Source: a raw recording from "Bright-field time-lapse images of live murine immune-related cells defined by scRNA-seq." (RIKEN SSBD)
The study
The depositors filmed single live mouse cells in bright field, then isolated each with an automated cell picker and profiled it by single-cell RNA sequencing, which gave its type. One set covers three cell lines; the other, which includes this movie, covers primary peripheral blood mononuclear cells (CD4+ T, CD8+ T and B cells).

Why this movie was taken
It is one of many recordings pairing a cell's live appearance with its sequencing-defined type; it was not chosen for a particular event. It shows one primary CD8+ T cell. No treatment, stimulus or control is recorded; medium, temperature and substrate are unknown. Greyscale transmitted light, one focal plane, Nikon Ti2-E, 20x objective; brightness is optical contrast and depends on focus, not a reporter. 30 frames, 1 min apart, 0 to 29 min. The field is 32 x 32 µm, enlarged 4x (0.08 µm per pixel as shown; original 0.32 µm), with fixed contrast and no averaging. The crop appears to be re-centred on the cell in each frame (inferred), so travel cannot be read from position. Any other cell in view is of unknown type.

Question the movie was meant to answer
What do the outline, surface and internal texture of this cell look like over 29 minutes, and do they change?

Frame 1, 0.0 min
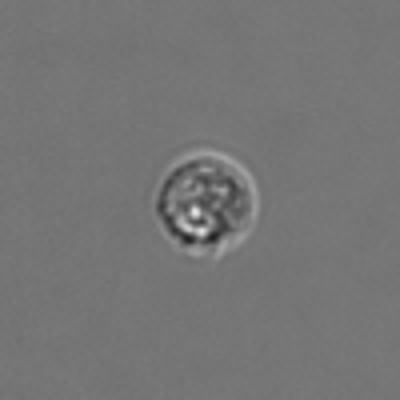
A CD8+ T cell patrols blood and lymphoid tissue, testing other cells for foreign peptide on MHC class I, and can become a killer once activated. In resting lymphocytes generally, a large nucleus nearly fills the cell, leaving a thin rim of cytoplasm that holds mitochondria, the centrosome and a few lysosomes. Beneath the membrane, cortical actin and myosin, linked to the membrane by ERM proteins, hold the cell round and support short microvilli. Chemokine or antigen-receptor signals loosen that cortex, so the cell polarises with a leading edge and a trailing uropod. No such stimulus is recorded here, so the recording asks how much a primary cell's outline and interior change on their own over 29 minutes.

At the start the cell is rounded and unpolarised, about 7–8 µm across, which fits a small, probably resting lymphocyte. Its edge is smooth and continuous except for a short, thin projection at one place, perhaps a microvillus bundle, a small membrane fold or a retraction remnant. The interior is coarsely mottled, plausibly from chromatin and overlying organelles, with highly refractile spots gathered near one margin and a smoother, paler zone beside the projection that may be cytoplasm or a shallow bleb. The intact outline and retained internal contrast suggest a living cell, though one frame cannot prove it.

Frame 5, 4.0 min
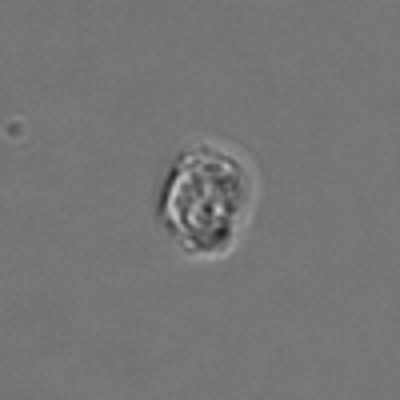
The T cell polarises and for a few minutes moves with a thin front leading, so its round shape at the start was only a passing state; a naive cell can be motile, so this need not mean activation. Within a minute the cell becomes kidney-shaped, with an indented flank and a small knob. By 2 min its body is elongated, and a pale, organelle-poor fringe extends about 3 µm beyond one end and along a flank. This is probably a lamellipodium built by Arp2/3-branched actin, although a broad bleb is possible. Against the fixed background the cell moves about 5 µm in the first minute and 10–11 µm in each of the next two, turning toward the fringed end as it goes, which fits a working leading edge. The front does not last: the cell is wedge-shaped at 3 min and a compact, irregular oval at 4 min, and its displacement drops to about 6 µm per minute.

Local actin growth and myosin II contraction probably take turns here; mouse cytotoxic T cells in collagen without chemoattractant also cycle through front widening and extension about every 100 s (PMC9090490). Tumbling could change the outline, but not readily create the indentation and fringe. The refractile spots come and go, perhaps from organelle movement, rotation or focus. This vigorous reshaping strongly supports viability.

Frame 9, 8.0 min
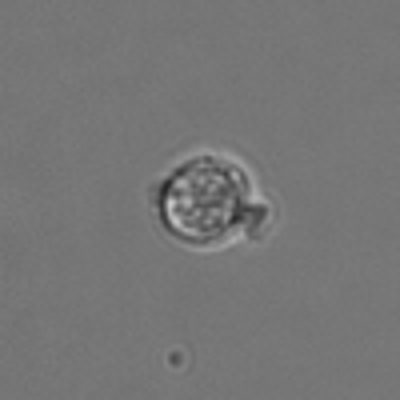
The T cell rounds up, then protrudes again from one small site, so its remodelling now alternates between near-rounding and local extension. At 5 min it is still asymmetric, with small irregularities at one end. By 6 min it is almost round and about 7 µm across, probably because actomyosin tension pulls the surface in and excess membrane is stored in folds and microvilli. At 7 min the cell stays compact, with one flank roughened. By 8 min it carries an angular, hooked projection reaching about 2 µm from an otherwise round body.

The angular form fits a folded actin-rich lamella better than a simple round bleb. A small uropod, adherent debris or a protrusion rotated into view also remain possible, and one frame cannot separate them. The body stays round while the projection appears, so the remodelling seems local rather than whole-cell polarisation. The interior looks more evenly granular, perhaps from chromatin, although rotation or focus could also explain this.

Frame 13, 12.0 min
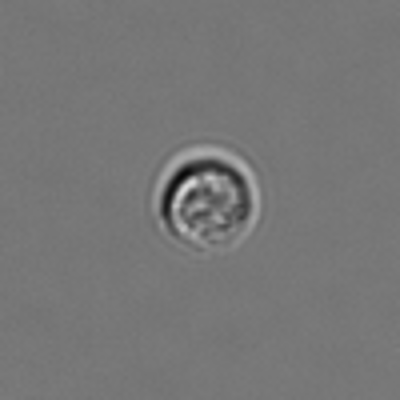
The T cell stays round, about 7 µm across, while the surface projections shrink, so the cell is probably settling into a compact state in which cortical tension outweighs protrusive actin. The hooked lamella is gone by 9 min, when a ragged, finger-like tuft of about 2 µm stands at a different edge. Only a small nub shows at 10 and 11 min, each time elsewhere on the rim, and almost nothing projects at 12 min.

New sites may fire and collapse in turn, or one persistent tuft, perhaps a retracting lamella or uropod remnant, may be carried around as the cell rolls. The cell is clearly travelling: between 8 and 12 min it moves about 6–9 µm per minute in a nearly constant direction, while a nearby particle keeps its place against the fixed background. That speed suits T-cell crawling, but the body is round and the tuft at 9 min points away from the travel, so a loosely attached cell carried along by a weak current is at least as plausible.

The heavier rim at 12 min may be a change in focus.

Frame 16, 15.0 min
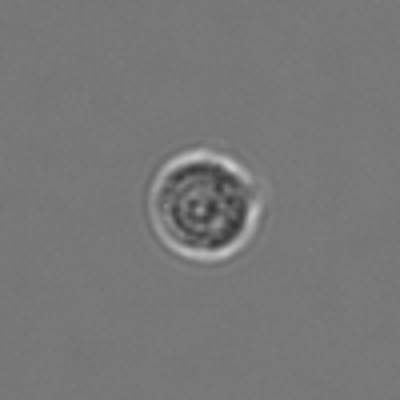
The T cell breaks its quiet state and protrudes again, so the settling I suggested at 12 min was only a pause. By 13 min one side is drawn into a tapered point reaching about 2 µm, and the body slopes into it, unlike the hooked projection at 8 min on a round body. The cone points the way the cell is travelling, at about 8–11 µm per minute, so actin pushing outward fits better than an adhesion holding the cortex back, which would leave a trailing point; a blunt pressure-driven bleb also fits less well.

The cone is gone a minute later, when two small nubs stand about 5–6 µm apart on the same side. Two at once weaken the idea of a single tuft carried around by rolling, though they could be the two ends of one collapsing fold. By 15 min the cell is nearly round, with one faint nub on that side, so cortical tension has probably won again.

The rings inside at 15 min are probably diffraction from a focus change, not reorganised organelles.

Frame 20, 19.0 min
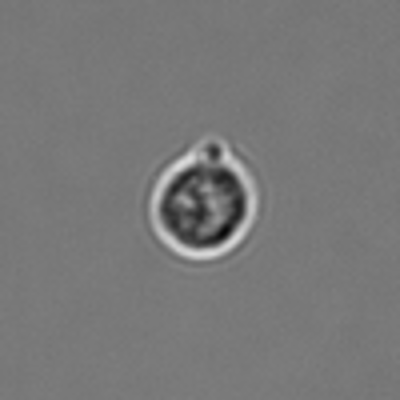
The T cell keeps one weak spot on its rim active for several minutes, then shows a compact knob elsewhere, so the rounding at 15 min was another brief pause. The rim stays interrupted on the same side from 15 to 18 min. The body narrows to an oval at 16 min, and by 17 min a pale fringe of about 2 µm spreads from that side while the neighbouring flank roughens. Actin-driven ruffling fits this best. The fringe has collapsed by 18 min, leaving a slightly angular body.

At 19 min a rounded knob, about 2 µm wide, stands roughly a quarter-turn or less away on a nearly round cell. Its smooth dome has the shape of a pressure-driven bleb, but it lies toward the rear of the cell's travel, and mouse cytotoxic T cells blebbed when Arp2/3 was depleted while controls did not (PMC7028084). A small uropod is therefore at least as likely, and the old fringe folded and carried round by rolling is also possible.

The smooth crescent inside at 17 min may be cytoplasm beside a displaced nucleus; as it lasts one frame, tilt or focus could also explain it.

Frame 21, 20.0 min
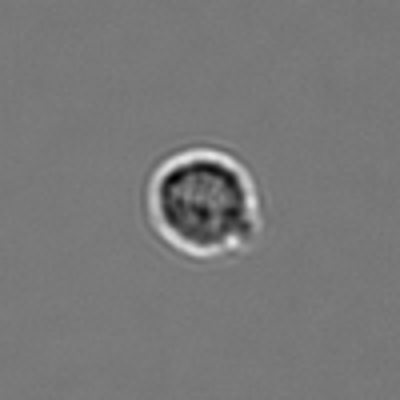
The T cell no longer shows its rounded knob, and its only surface disturbance is now a low, ragged bulge a little over a quarter-turn around the rim. The bulge stands about 1 µm beyond an otherwise round body. The rim is broken there over about 3 µm, and dark, granular material continues from the cell body into the gap, so this is probably an outpocketing of cytoplasm rather than attached debris.

Two readings fit. The knob may have been pulled in while a second weak spot opened elsewhere; blebs of Arp2/3-depleted mouse cytotoxic T cells grow in about 19 s and retract in about 32 s (PMC7028084), so a whole cycle fits between frames. Alternatively, one protrusion was carried round as the cell rolled. The bulge faces the cell's travel whereas the knob lay toward its rear, and the mottling inside does not clearly turn by the same angle, so two separate sites are slightly favoured, although tilt or focus could hide a turn. The finer granularity inside could also reflect rotation or focus, so it does not show that chromatin or organelles have reorganised.

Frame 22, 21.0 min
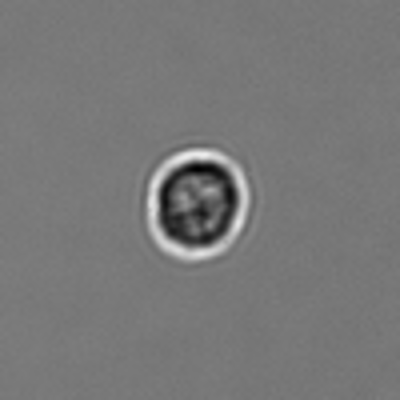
The T cell has lost its ragged bulge within a minute and closed its outline, so it has probably pulled the outpocketing back in and restored an even cortex. The rim is now unbroken all round, where about 3 µm of it was interrupted before. The body is a smooth, slight oval, roughly 7 by 8 µm. In blebbing cells generally, actin and myosin reassemble under the detached membrane and retract it on about this timescale, and a collapsing ruffle could finish just as quickly.

Rolling in the plane of view cannot by itself explain a projection that vanishes; the cell would have to turn it above or below the focal plane. Shedding also seems less likely, as no fragment lies nearby, though one could have drifted off.

The interior looks more coarsely mottled and its dark margin more even, which rotation or focus could produce without any nuclear change.

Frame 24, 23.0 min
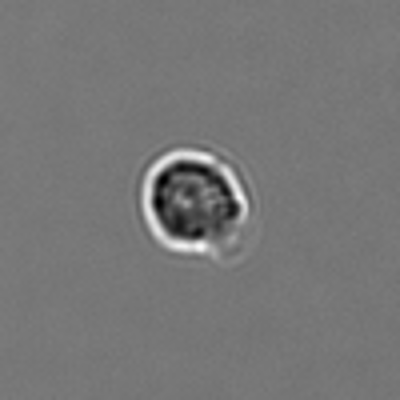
The T cell ends its closed, smooth state within a minute and reopens its surface at two sites, and by 23 min one of them has grown while the other has nearly sealed. At 22 min the rim is interrupted on two sides about a third of a turn apart, and the body between them is angular. At 23 min a pale, ragged outgrowth reaches about 2 µm through a 3–4 µm gap, while only a slight notch remains at the second site.

Both sites keep roughly the same spacing yet shift around the rim in the same direction, which suggests that the cell rolled modestly as it remodelled; two new sites could also have opened by chance. The outgrowth's low contrast and uneven edge fit a thin, organelle-poor actin lamella better than a smooth bleb, though one out of focus could look similar. The straightened flank beside it suggests local cortical tension. The outgrowth faces the way the cell is travelling, at about 11–12 µm per minute, as a leading lamella would, but it has not yet lasted long enough to count as a stable front.

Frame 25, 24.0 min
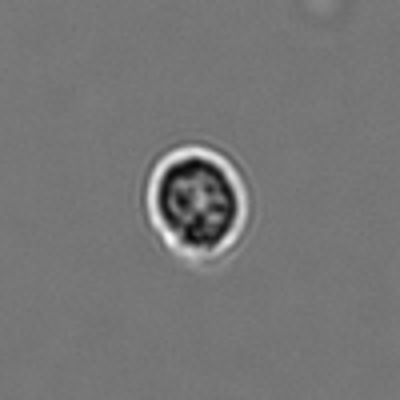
The T cell pulls in most of its outgrowth within a minute and almost closes its surface, so the protrusion at 23 min was another brief excursion rather than the start of a front. The pale lamella of about 2 µm has shrunk to a faint stub under 1 µm, where the rim is still thin and uneven. The second notch has sealed, and the straightened flank has rounded out into a smooth oval of about 7 by 8 µm. Actin disassembly at the lamella, with myosin contraction restoring an even cortex, would probably produce this.

The stub sits about an eighth of a turn from the earlier gap, shifted the opposite way from the sites a minute before, and the mottling inside does not clearly turn with it. One remaining edge of a collapsing fold therefore fits better than rolling.

The interior is again coarsely mottled inside a heavy dark margin, as at 21 min when the outline was also closed. A rounder, thicker cell might refract light more strongly, but focus or rotation could do the same, so chromatin need not have changed.

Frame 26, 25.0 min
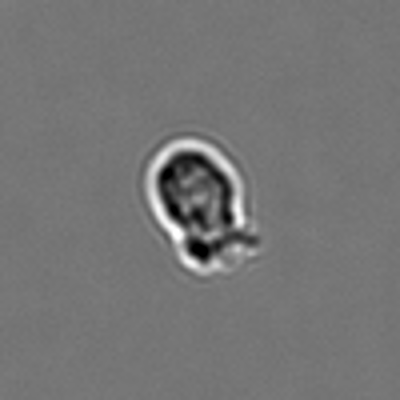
The T cell now elongates along one axis and pinches off a distinct end compartment, its strongest polarisation since the early minutes. The oval of about 7 by 8 µm becomes a pear shape nearly 11 µm long. Its broad, smooth end keeps the mottled interior, probably mostly nucleus, while the other end narrows to a neck. Beyond the neck sit a dense knob about 2 µm wide and a thin, bent strand reaching sideways past the flank, with a paler, uneven fringe along it.

Myosin-driven constriction of the cortex at the neck, with actin growth beyond it, would probably produce this. The strand and fringe fit a folded lamella or ruffle seen edge-on, while the knob could be a uropod packed with organelles or a thick fold of the same lamella. The cell moves about 11 µm over this minute, with the pinched end facing broadly forward, which favours a leading lamella over a trailing uropod. It moved just as fast when round, so this new shape need not be what drives it.

The stub at 24 min lay at this same end, so that site was probably still primed and my "brief excursion" reading was premature.

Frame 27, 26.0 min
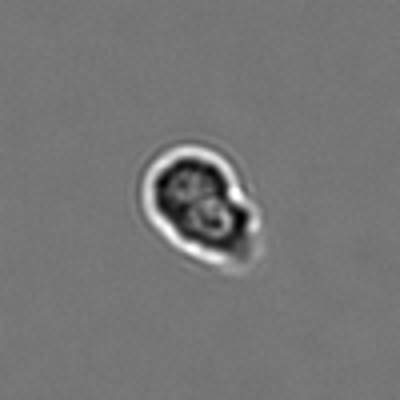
The T cell keeps its elongated, polarised shape for a second minute, while the pinched-off compartment reopens into the body. The cell is still roughly 11 µm long, but the knob and bent strand are gone and the same general end is now broad. It carries a smooth, low-contrast cap about 1–2 µm deep, probably organelle-poor cytoplasm in a lamella or shallow bleb. The cap faces forward as the cell moves about 9 µm in this minute, so this end is more likely a front than the uropod I considered.

The constriction is now a one-sided notch nearer mid-body, with a dark band crossing inside it and a mottled zone on either side. Cell contents may have pushed through the neck toward the cap, with the nucleus bent or indented at the waist, as in crawling lymphocytes generally. The ring-like zone nearer the cap could instead be clustered organelles, or a focus effect. The axis has also swung slightly, so rolling or a turn of the whole cell may contribute.

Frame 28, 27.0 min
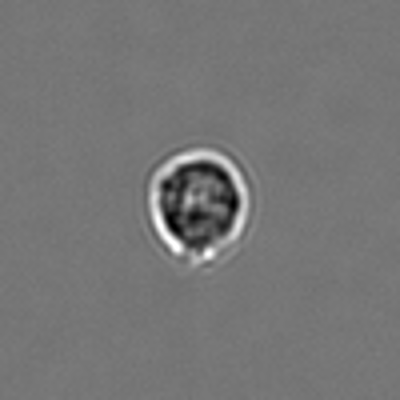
The T cell abandons its polarised shape within a minute and rounds up, so the elongation that began at 25 min lasted only about two minutes and did not become a stable front. The body shortens from roughly 11 µm to a near-round 7 by 8 µm, and the waist and smooth cap are gone. Loss of actin support in the cap, with tension evening out around the cortex, would probably draw the contents back into one compartment. Turning end-on could also shorten the outline, but would not easily leave the remaining side stub. The cell still moves about 10 µm in this minute, no slower than when elongated, so its travel does not depend visibly on the polarised shape.

That stub reaches less than 1 µm through a rim gap of about 2 µm. It lies about an eighth of a turn from the former cap, so it may be that cap's remnant shifted by rolling, or a new site.

The two interior zones have given way to one mottled mass. A nucleus released from the waist could do this, as could rotation or focus, so the nuclear bending I suggested remains unproven.

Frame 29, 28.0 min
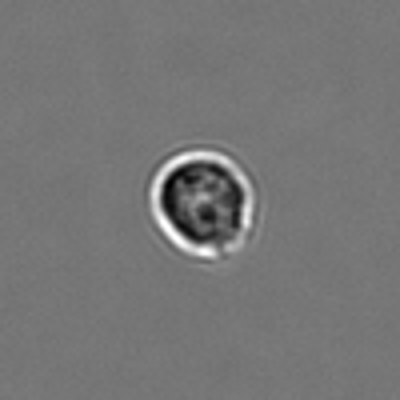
The T cell stays rounded for a second minute and nearly reseals its surface, so the collapse of its polarised shape has held, though one patch of cortex remains uneven. The stub is gone, and the rim gap has narrowed from about 2 µm to under 1 µm. Beside it lies a fainter, thinner rim over about 2 µm, with pale, smooth material behind it. This is probably organelle-poor cytoplasm under a thinly supported membrane, either a shrinking lamella or a new shallow bleb.

The gap lies roughly a twelfth of a turn from its earlier position, and a dark spot inside has shifted the same way, which fits slight rolling. Rolling alone would not narrow the gap or smooth the opposite flank, so the cortex has probably also been remodelled.

The dark spot, just over 1 µm wide, is now more compact. It could be dense chromatin or overlying organelles, but focus could sharpen it too, so a nuclear change is not shown.

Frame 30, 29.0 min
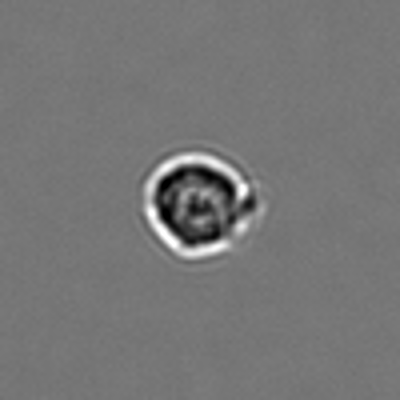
The T cell ends the recording by protruding again, so the resealing at 28 min was one more pause. The near-closed rim opens over about 3 µm, and a narrow, dense strand runs obliquely from the cell's edge to about 1.5 µm beyond it, with a faint, uneven fringe around its tip. A folded actin-rich lamella or ruffle with cytoplasm drawn into it fits better than a smooth bleb. The strand stands on the side facing the cell's travel, so a small uropod is less likely. The body stays compact but becomes more angular, suggesting uneven cortical tension.

The opening overlaps and extends beyond the patch of thin rim seen a minute ago, while a straightened flank holds its place. That favours renewed activity at a weakened cortical site over simple rolling.

The interior is now mottled in a ring-like pattern, which focus or rotation could produce. Over 29 minutes the cell moved about 230 µm net while its outline changed repeatedly without a lasting polarised shape, whereas lasting internal reorganisation remains unproven.

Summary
This CD8+ T cell probably balances two opposing systems. Actin assembly pushes out local protrusions, while actomyosin tension in the cortex pulls the surface back towards a sphere. Both are inferred, as nothing is labelled.

The cell began rounded, about 7–8 µm across, with one thin projection. It then became kidney-shaped and, by 2 min, elongated with a pale fringe, probably a lamellipodium. From 1 to 3 min it moved 10–11 µm per minute and turned toward that fringe, the best evidence here for active crawling. From 5 to 12 min it mostly rounded up, showing only small projections, including a hook at 8 min. Cones, nubs and ruffle-like fringes appeared from 13 to 18 min, then a knob, perhaps a small uropod or bleb, at 19 min and a ragged bulge at 20 min. The outline closed fully at 21 min and reopened at two sites at 22 min. A second elongation, about as long as the one at 2 min, came at 25–26 min, with a constriction and then a smooth cap. The cell rounded by 27 min, nearly resealed at 28 min and protruded again at 29 min. Measured against the fixed background it travelled about 230 µm net, at 4–12 µm per minute and almost straight after 4 min, whether round or elongated.

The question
The movie answers the question partly. It is clear for outline and surface: the cell alternates between a compact, nearly round body with a smooth rim (0, 15, 21 min) and a body with lamella-like fringes, knobs or strands (2, 8, 17, 29 min), and it elongates strongly at 2 and at 25–26 min. Most protrusions change or vanish within one to three minutes, so no single frame describes this cell.

The answer is weak for internal texture. The interior is mottled at 0 min, ringed at 15 min, coarse inside a dark margin at 21 min and divided into two zones at 26 min. Over the same time the bright rim strengthens about threefold, mostly between 12 and 23 min, which fits a slow change of focus or cell height. In another recording a CD8+ T cell that stays round shows its rim and interior reverse contrast, so such changes need no reorganisation. Cells of this type also differ: of three others compared, one stays round, one reshapes much as this one does, and one is elongated with a tail for much of the time. One cell cannot show what typifies CD8+ T cells.

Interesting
First, the cell repeatedly protrudes and recovers without an obvious trigger. This could reflect an excitable actin network in a searching cell, or a response to handling or the substrate. Mouse cytotoxic T cells in collagen without chemoattractant also cycle in shape about every 100 s (PMC9090490). I am fairly sure of the repeated reshaping, but not of its cause, and one frame a minute is too slow to time it. Imaging every few seconds with an F-actin reporter, with and without Arp2/3 or myosin II inhibition, would separate lamellae from blebs.

Second, the long straight travel may be largely passive. Four of five other T cells compared, including the round one, moved in broadly the same direction, which suggests a weak current or stage drift, although a particle beside this cell kept its place against the background. Yet from 23 to 29 min every opening lay within about 45° of the travel direction. That is hard to explain by rolling and could mark a weak cortical patch, residual polarity or a leading side. My confidence is moderate for the bias and low for its cause. Tracking fixed and floating beads together with the cell, and labelling the centrosome and ERM proteins, would test it.

Third, a dark band crosses the waist at 26 min and is gone at 27 min. The nucleus may have been squeezed and then released. My confidence is low, because focus could mimic this. A live DNA dye with fast z-stacks would show nuclear shape.

